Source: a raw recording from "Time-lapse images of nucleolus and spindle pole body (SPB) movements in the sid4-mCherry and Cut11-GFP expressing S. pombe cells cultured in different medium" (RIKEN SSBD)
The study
Live Schizosaccharomyces pombe grown in five media (YEA with 3% glucose as reference, YEA with 0.04% glucose, YEA with 3% glucose and NH4Cl, EMM, EMMG) were imaged to ask how nutrients affect movements in the nucleus. Each medium was imaged on a single day.

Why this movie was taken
It is one of several fields of cells in EMMG minimal medium (glutamate as nitrogen source by the standard recipe), not chosen for any event. Green is Cut11-GFP, nuclear envelope. Magenta, taken about 5 s after green, is uncertain: the archive lists Sid4-mCherry (spindle pole body), but the dataset name and the roughly 1 µm body suggest a nucleolar label. Overlap is white. Spinning-disk confocal, 61 frames 30 s apart, 0 to 30 min; 512 x 512 px, 0.16 µm per pixel (about 82 µm across). Each frame is a maximum projection of 41 planes 0.2 µm apart, lightly smoothed, so depth is lost and envelopes can look like mottled discs. Contrast is fixed, with no bleaching or drift correction. Eleven wholly black frames are missing files. No stimulus is recorded; temperature and time in medium are unknown.

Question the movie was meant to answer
How, if at all, do the nuclear envelope and the red-marked body move or change shape over 30 min in this medium?

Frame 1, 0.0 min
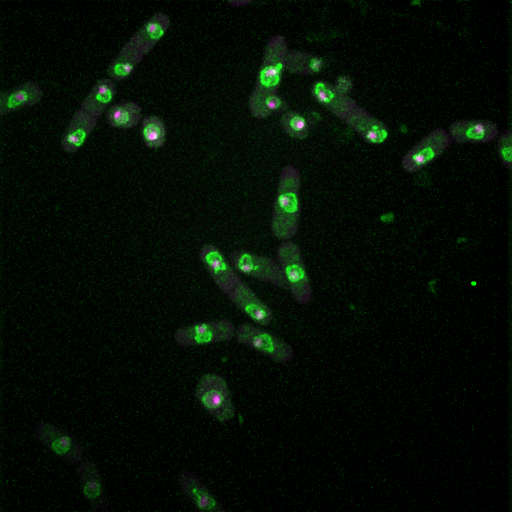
These fission yeast cells each carry a nucleus bounded by an envelope studded with pores containing Cut11, a membrane-anchored nucleoporin that also helps anchor spindle pole bodies during mitosis. In other work, growing microtubules push on the interphase nucleus and keep it near the cell centre, with the spindle pole body on the envelope and the nucleolus usually on the opposite side. Mitosis is closed: the envelope stretches and divides without breaking down. The experiment asks how far the envelope and the second marked body move and deform when glutamate supplies the nitrogen.

Nearly all the nuclei here look to be between divisions, with compact Cut11 outlines and no stretched or dumbbell-shaped nucleus. Several end-to-end pairs have nuclei far apart, probably recently divided sisters. Most nuclei carry a single body, off-centre and often against the envelope; its breadth of about 1 µm fits a nucleolar domain better than a spindle pole body, though the label remains unsettled.

The cells are not uniform. Many rods have strongly labelled, uneven envelopes, some with small projections, whereas several short, rounded cells have smoother, weaker Cut11 outlines and a more intense body. That could reflect different physiological states or expression levels, but one frame cannot tell, nor show motion.

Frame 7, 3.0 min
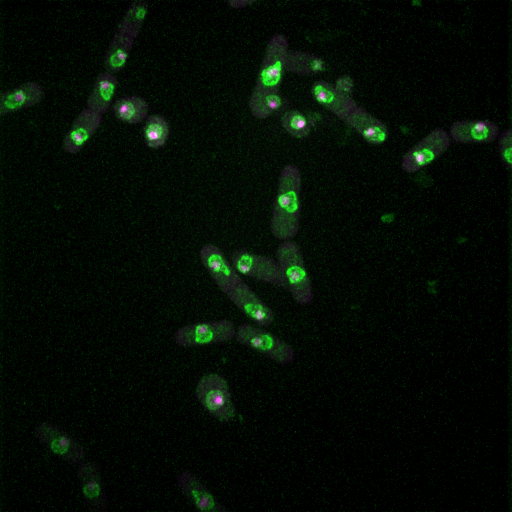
Two sister cells begin to part at their septum, while interphase nuclei change shape and hold their places. In the pair lying end to end with the uppermost pair, the two cells are still in line in the Cut11 exposure at 1.5 min and sharply kinked in the exposure about 5 s later. So abrupt a hinge at the division site suits a septum giving way, probably under turgor. The uppermost pair, touching its tip, is displaced in the same few seconds, leaves view at 2.0 min and returns shifted; the gap between body and envelope there at 1.5 min is therefore cell movement between the two exposures, not detachment.

In the central group, one nucleus loses a short Cut11-marked side projection by 1.5 min, and its neighbour ends with a longer protrusion toward the cell middle. The large nucleus near the top keeps its projection. Growing microtubules pushing on a pliable envelope could produce such minute-scale changes, but microtubules are unlabelled and rotation under projection could contribute.

The second marked body generally keeps its side of the nucleus, consistent with a tethered domain. The weaker-Cut11 rounded cells look steadier. No nucleus elongates into a mitotic form.

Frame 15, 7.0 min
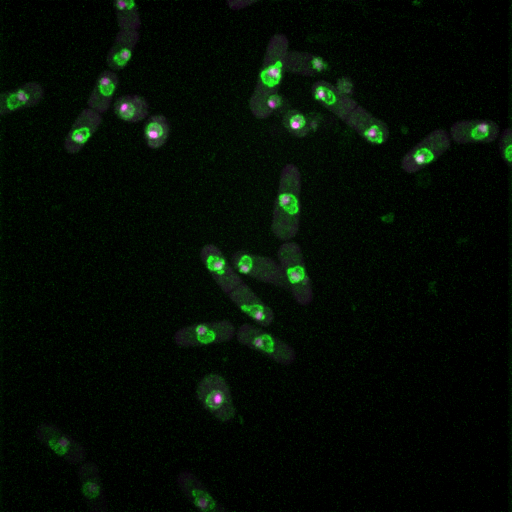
Interphase nuclei keep remodelling their envelopes without travelling far within their cells. In the central end-to-end pair, the upper nucleus still has its long Cut11-marked protrusion at 3.5 min, but this is shorter by 5.0 min and largely gone by 7.0 min. Its lower partner has meanwhile drawn out a tapered extension toward the junction between the cells. The nearby single rod's angular nucleus becomes more oval. This reversibility fits transient local forces, probably from microtubules, on a compliant envelope, although rotation could contribute. The large upper nucleus again retains its projection, so a longer-lived membrane fold or attachment is possible there.

The second body mostly keeps its side of the nucleus. In one rounded cell beside the upper group, however, it shifts across the nuclear outline by roughly half a micrometre or more; nuclear rotation or cell rolling could explain this without detachment.

The uppermost pair is still straight, with a septum line across it, at 5.5 min and is bent at that line by 7.0 min. Its sister cells are therefore probably separating, the second such opening here, and they carry their nuclei round passively. No nucleus enters a visible mitotic elongation.

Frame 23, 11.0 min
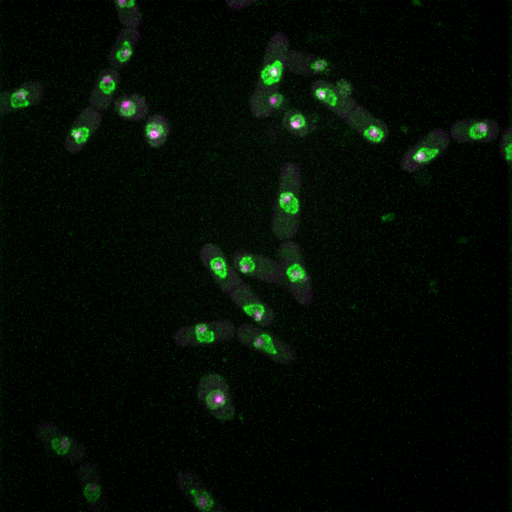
The interphase nuclei keep redistributing their envelopes, and protrusions appear and retract in different cells at different times. In the central end-to-end pair, the lower nucleus shortens its long taper by 8.0 min, draws it out again by 9.0 min and pulls it in by 10.0 min, ending as a compact wedge, while the upper one settles into an oval along its cell. Below them, the right-hand rod's nucleus is still compact at 9.5 min but has a pointed extension toward the far cell tip by 11.0 min. A rod at the right lengthens its nucleus along the cell axis; its single body stays at one end, with no dumbbell shape to suggest anaphase.

The large upper nucleus holds its projection through 9.5 min, then shortens it to a low bump, which weakens my earlier suggestion of a lasting fold or attachment. Axial tapers would suit pushing or pulling through microtubules, though tilt could mimic some of this.

The second body largely keeps its side of each nucleus. In the rounded cells it only wobbles against a steady outline, so envelope deformation need not displace it.

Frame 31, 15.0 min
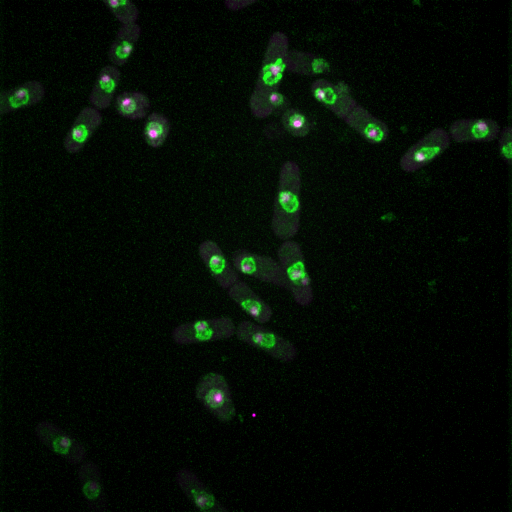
Interphase nuclei go through further rounds of envelope extension and recoil, so these deformations look like repeated, reversible loading. In the pair to the right of the upper group, the upper nucleus draws a taper toward its partner by 12.5-13.0 min, then withdraws it by 15.0 min. In the central pair, the upper nucleus briefly sharpens around 12.5 min and rounds up again. The right-hand rod below them loses the point it had at 11.0 min. The long nucleus near the right edge shortens near 13.0 min, then tapers again along the same axis. The large upper nucleus regrows its projection on the same side, so a preferred site of force or spare membrane is probable.

The central pair's sister cells bend at their septum between 11.0 and 12.0 min, the third opening of this kind, so some change in their nuclear outlines may come from cell rotation rather than microtubules.

The second body mostly stays on its original side. Beside the nucleus of the rod just below the large central one, however, an extra body becomes distinct outside the main Cut11 outline by 13.5 min, with faint Cut11 signal next to it. This is more likely another nucleus entering the imaged depth than a fragment. No nucleus shows mitotic elongation.

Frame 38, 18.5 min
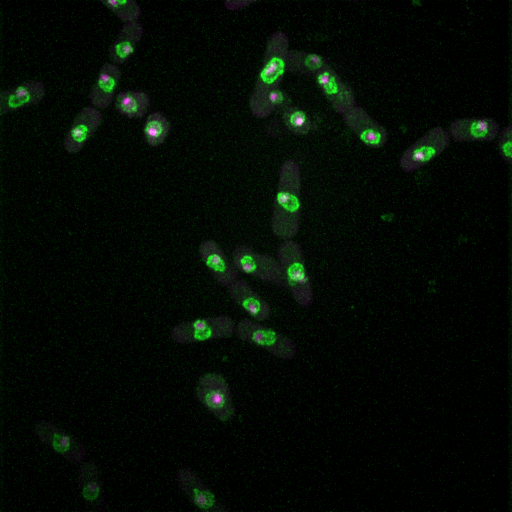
The large upper nucleus changes from a lobed interphase form into one that looks ready to divide. It is still lobed at 17.0 min, but by 18.5 min its projection has merged into a smooth oval about 4.9 µm long, lying along the cell axis, and its marked body is drawn out into a bar along that same axis. Recoil of the envelope alone would not stretch the body, so an intranuclear spindle has probably begun to act, although tubulin is unlabelled.

In the pair to its right, the sister cells kink at their septum between 16.0 and 16.5 min, the fourth such opening. The upper cell swings with it, and its nucleus looks narrow and pinched at 16.0-17.0 min, with the body at the end away from its partner; rotation could account for much of that change. The neighbouring weak-Cut11 cell shifts at the same time, and its nucleus comes more fully into the imaged depth as a smooth disc with a visible body.

In the left-hand lower rod, the body occupies a distinct Cut11-bounded lobe. A body filling part of the nucleus suits a nucleolar domain better than a spindle pole body. The long nucleus at the right shortens to a pear shape. No nucleus shows anaphase separation.

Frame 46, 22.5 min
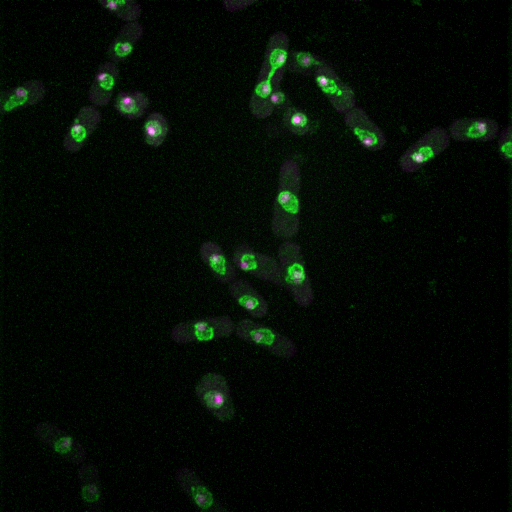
The large upper nucleus is dividing by closed mitosis, the first clear division in this field. Its Cut11 envelope lengthens from about 4.9 µm to 6.2 µm by 20.0 min, when a waist is forming and the bar-shaped body has parted in two, and by 22.0 min it has become two rounded daughter nuclei joined by a thin bridge. At 22.5 min the bridge is still continuous and the whole is 8.6 µm long. The steady rate, about 0.9 µm/min, suits anaphase B, when in other work the spindle elongates strongly [PMC10823497]; here it does so inside an unbroken envelope.

Each daughter inherits a marked body. Both sit within the daughters rather than clearly at their leading tips, and they came from one stretched mass, which fits segregating nucleolar material better than spindle poles.

The neighbouring weak-Cut11 nucleus starts to shift along its cell from about 20.0 min and by 22.5 min has a short Cut11 tail on its trailing side, with its body toward that side. A second anaphase is possible, with only one end of the nucleus in view.

In the pair to the right, both nuclei draw tapers toward each other, the upper one beaded. Neither forms a dumbbell, so these look like continued interphase deformation.

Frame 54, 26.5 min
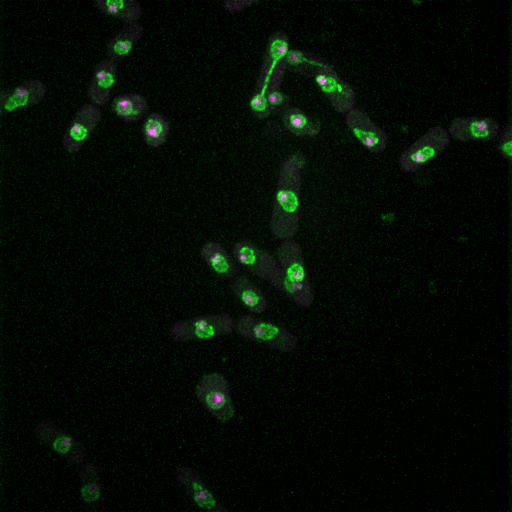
Anaphase B carries on in the upper dividing cell, where the spindle has probably pushed the daughter nuclei close to opposite cell ends. Their centres separate from about 5 to 9 µm, near 1 µm/min, while the Cut11 bridge thins but stays continuous, so the envelope has not visibly severed. Each rounded daughter keeps its body.

Beside it, the weak-Cut11 nucleus shifts about 2 µm along its cell, trailing a Cut11-positive thread that lengthens to several micrometres. Its speed, about 0.5 µm/min, is half the separation rate next door, as expected of one daughter moving away from a fixed midpoint. The far part of this tilted cell fades from the imaged depth and passes behind a neighbour, so the lack of a visible sister is weak evidence against division. A second anaphase seen from one end is probable; a drawn-out membrane tether is not excluded.

In the rod below the large central one, a dimmer Cut11 outline with its own body lies partly under the bright nucleus. That body was already there before this interval, and the two do not move apart steadily, so an overlapping nucleus from another cell is likelier than lobing or anaphase. The large central rod's nucleus stays a steady oval.

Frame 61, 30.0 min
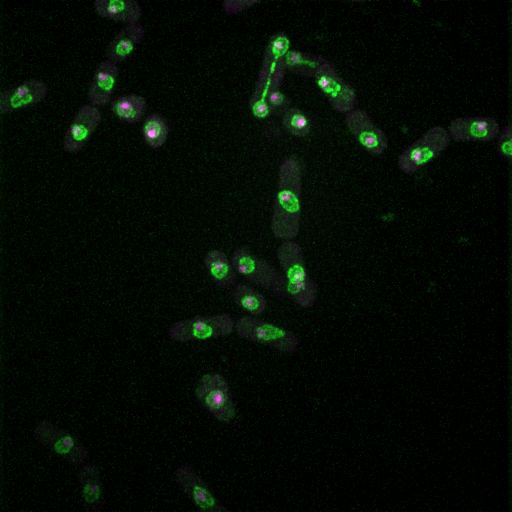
Late anaphase B is coming to a halt in the upper dividing cell: its daughter nuclei, now almost at the cell ends, move from about 9.0 to 10.3 µm apart, less than half the earlier rate, with no further gain after 29.0 min. The Cut11 bridge becomes patchy and very faint near its middle by 29.5-30.0 min. In other work, pores in this midregion are dismantled and the envelope then breaks down locally [PMC11148042]; that may be starting here, but thinning could look similar, and severing is not proven.

The neighbouring weak-Cut11 nucleus also stops moving, and its thread becomes beaded and shortens in the last minute or so. That matches the timing next door and fits a late anaphase bridge whose far daughter lies out of view, although a retracting tether remains possible. In the lower group, the dimmer outline keeps its own body beside the brighter nucleus, as a separate, overlapping nucleus would.

Interphase recoil continues: in the right pair, the lower nucleus retracts its taper between 28.0 and 29.0 min, a lower rod's nucleus grows one, and a rounded cell's nucleus pushes out a brief nub at 27.0-28.0 min, so those cells are not wholly static. Over 30 min, most envelopes reshape reversibly while their bodies mostly keep their side.

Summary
In this fission yeast field, the nuclear envelope behaves as a compliant boundary that changes shape in interphase and stays continuous as it is drawn out in mitosis. Throughout, many nuclei extend Cut11-marked tapers or projections and withdraw them within minutes, while remaining near their place in the cell. Microtubule pushing is the likely force, but microtubules are unlabelled. Rounded, weak-Cut11 cells mostly keep steadier outlines.

One nucleus clearly divides. The large upper nucleus is a smooth oval with a bar-shaped body by 18.5 min, is waisted with two bodies by 20.0 and forms two lobes on a bridge by 22.0. The daughters separate from about 5 to 9 µm between 22.5 and 26.5 min, reach 10.3 µm by 29.0 and then stop near the cell ends. The bridge becomes patchy, but severing is not shown. A weak-Cut11 neighbour probably divides at the same time, with its sister nucleus out of view.

Sister cells also part. Four end-to-end pairs, each already crossed by a septum, kink there at about 1.5, 5.5-7.0, 11-12 and 16-16.5 min.

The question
Partly answered. Most interphase nuclei remodel their envelopes reversibly over minutes, as the central pair (3.0-11.0 min) and the right pair (12.5-15.0 and 28.0-29.0 min) show. The marked body mostly keeps its side of the nucleus and does not visibly fragment; an extra body beside one lower rod's nucleus from 13.5 min probably belongs to another, overlapping nucleus. In mitosis, the body stretches into a bar and passes to both daughters (18.5-30.0 min).

Projection hides depth, and some shape change is whole-cell motion as sisters separate: the central pair's upper cell also looks shorter by 30.0 min, so tilting may contribute to its nucleus rounding. The body's identity stays unproven, although its breadth and its stretching in mitosis favour a nucleolar label. One medium alone cannot show a nutrient effect.

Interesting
1. The weak-Cut11 nucleus beside the dividing cell moves at about 0.5 µm/min, half its neighbour's separation rate, trailing a thread that beads as the neighbour's bridge does (20.0-30.0 min). It is probably one end of a second anaphase, its sister beyond the imaged depth or behind a neighbour; a membrane tether is the alternative. Confidence is moderate. A deeper stack with tubulin and DNA labels would test this.

2. The upper nucleus repeatedly regrows a projection on one side, then smooths before dividing. Spare membrane may be absorbed as mitosis begins. Confidence is low, from one nucleus. A spindle marker and 3D envelope area measurements across many divisions would test it.

3. The pair end to end with the uppermost one is straight in one exposure at 1.5 min and kinked about 5 s later, so its septum probably gives way abruptly. Such openings swing cells and can mimic nuclear deformation. Confidence is high that the pair kinks at its septum and low for its effect on nuclear shape. Septum staining and fast brightfield imaging, with nuclear shape measured in 3D relative to each cell's axis, would test both.

